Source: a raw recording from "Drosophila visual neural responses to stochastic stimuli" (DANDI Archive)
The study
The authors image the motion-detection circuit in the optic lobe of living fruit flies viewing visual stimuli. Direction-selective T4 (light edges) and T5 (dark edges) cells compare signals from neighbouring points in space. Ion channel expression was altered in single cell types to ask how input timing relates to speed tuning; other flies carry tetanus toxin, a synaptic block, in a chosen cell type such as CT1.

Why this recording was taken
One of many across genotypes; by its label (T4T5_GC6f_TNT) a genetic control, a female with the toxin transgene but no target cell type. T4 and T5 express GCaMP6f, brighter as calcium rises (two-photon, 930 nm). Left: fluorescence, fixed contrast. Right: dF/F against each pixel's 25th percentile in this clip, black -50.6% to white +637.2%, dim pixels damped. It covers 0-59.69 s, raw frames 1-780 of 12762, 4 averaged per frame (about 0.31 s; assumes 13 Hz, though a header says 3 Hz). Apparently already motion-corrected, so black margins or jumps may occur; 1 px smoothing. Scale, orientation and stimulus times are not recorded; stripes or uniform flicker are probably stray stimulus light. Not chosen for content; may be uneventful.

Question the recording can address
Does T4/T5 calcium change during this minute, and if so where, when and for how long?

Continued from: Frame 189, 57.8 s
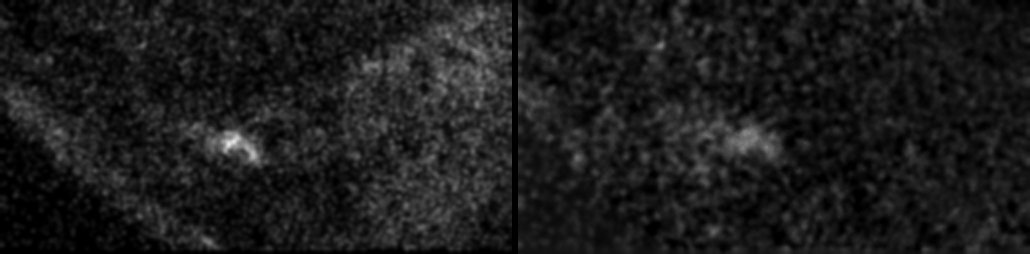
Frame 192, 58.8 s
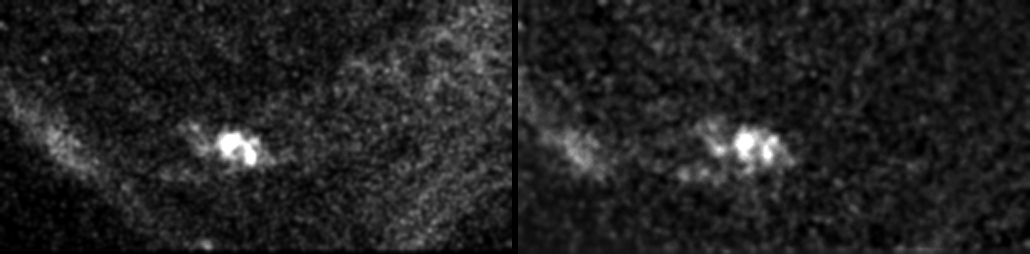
The T4/T5 group that began to respond at 57.2 s is now strongly active, so depolarising input probably continues and calcium enters faster than the cells clear it. Over about 1 s the arched clump resolves into two neighbouring clumps whose dF/F climbs step by step, with the one nearer the strip close to the top of the scale by 58.8 s. The parts rise in order along the layer: the side toward the strip was half risen by 57.8 s, the middle by 58.0 s, and the far part only now. This is the order of the 8.9 s event, so the drive may again be moving along the layer. Weaker spots on the strip side are raised from 58.2 s, probably side branches or neighbouring arbors.

The thin strip rises in step, its near end already close to its maximum at 58.2 s and the part farther along still climbing at 58.8 s. This third strong pairing with the near-end cluster favours linked arbors or shared retinotopic drive. If they are linked, T4 cells would fit: their dendrites form a thin layer in the proximal medulla, and their axons cross to the lobula plate (PMC6797552). That assignment is a guess, as the neuropils are not labelled. The far banded neuropil shows faint streaks but no clear dF/F rise.

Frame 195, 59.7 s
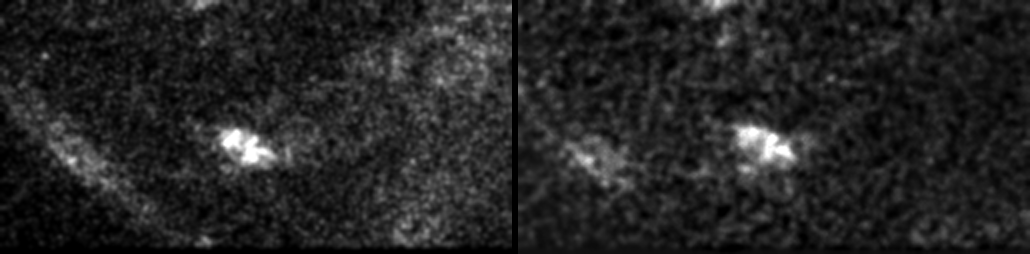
The T4/T5 group reaches its peak and begins to clear calcium, first in the cells that led. The clumps swell and merge at 59.1 s and stay near the top of the dF/F scale at 59.4 s, as the far end gains. By 59.7 s the leading end has fallen well below its 58.8 s peak, the far end is among the brightest parts and the spot beyond it has begun to rise. Activity has therefore shifted along the layer, as at 10.5 s.

The thin strip follows the same course: its near end peaked by 58.5 s, its middle peaks at 59.1 to 59.4 s, and then it falls. Signal lies between strip and cluster where the fine process ran at 10.8 s, again favouring linked arbors or shared drive.

The patch at the upper tissue edge brightens at 59.4 s, late in the response as at 11.1 s, and the dim tissue toward the strip led it again. This response thus repeats the order of the 8.9 s event about 49 s earlier and not that of the 33.5 s one about 24 s earlier, as a stimulus with two alternating versions would cause. The signal beyond the tissue edge is rising once more. The far banded neuropil shows no clear response. The clip ends before calcium returns to baseline, leaving this response's duration unknown.

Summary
T4 and T5 cells compare differently timed signals from neighbouring points in space. Preferred motion depolarises them, calcium enters and GCaMP6f brightens; calcium is then cleared and the reporter dims. In this control, the toxin has no target cell type, so their inputs should still transmit.

The cells spent most of the minute near resting calcium, with short, local responses in two main groups. A near-end group and part of the thin strip responded from about 8.3 to 12.5 s, 32.9 to 38 s, and 57.2 s until the clip ended, just past the peak. A second group, on the outer margin of the banded neuropil and deeper in it, responded at 0.3 to 2 s, 26.2 to 29.5 s and 50.5 to 53.5 s, without the strip. Weaker activity in the dim tissue and near-end group came at about 23 and 48 s. Most of the far banded neuropil was never clearly recruited.

The signal outside the tissue, probably stray stimulus light, rose and fell about threefold every 24.6 s. Near-end responses began as it rose, the weak ones came as it fell, and the two later outer-margin ones just after it had fallen. Under steady light or steady darkness the cells rested.

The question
The movie answers this largely. T4/T5 calcium clearly changes, most strongly in the near-end cluster and thin strip. The 11.1 and 59.7 s frames show both active, with dF/F raised several-fold in the cluster; 33.5 s shows a weaker early phase. The two complete near-end responses lasted about 4 and 5 s, and the two complete outer-margin responses about 3 s each. The last response's duration is unknown because the clip stops.

The movie cannot separate T4 from T5, identify layers or directions, or say what pattern was shown; the light level is indirect evidence only. One silenced fly opened for comparison cannot show the toxin's effect.

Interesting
First, the pattern repeats with the light. Five of the six flies compared, controls and one CT1-silenced, show nearly the same 24 to 25 s rise and fall in stray light (it is unclear in the sixth), so a programmed stimulus is very likely and an intrinsic rhythm unlikely. T4 responds to moving brightness increments and T5 to decrements (PMC5582866), so the near-end group and strip may be mainly T4, and the outer-margin group T5. Confidence is moderate to low, because the dim tissue responds at both phases. Stimulus logs and separate T4 and T5 labels would test it.

Second, the strip rose and fell with the near-end cluster in all three strong responses, with no clear lag, and a fine process joins them even at rest. They may be T4 dendrites in the medulla and T4 axons in the lobula plate, linked by neurites. The pairing is secure; its cause is not. Sparse labelling would show it.

Third, activity moved along the layer and the strip in the first and third near-end responses, but not in the second, when the order in the dim tissue was reversed. In all six flies the activity in the last 4 s resembles that of 48 to 49 s before more than that one light cycle before. Two alternating sweeps, perhaps in opposite directions, would explain this; confidence is moderate for the alternation and low for the directions.

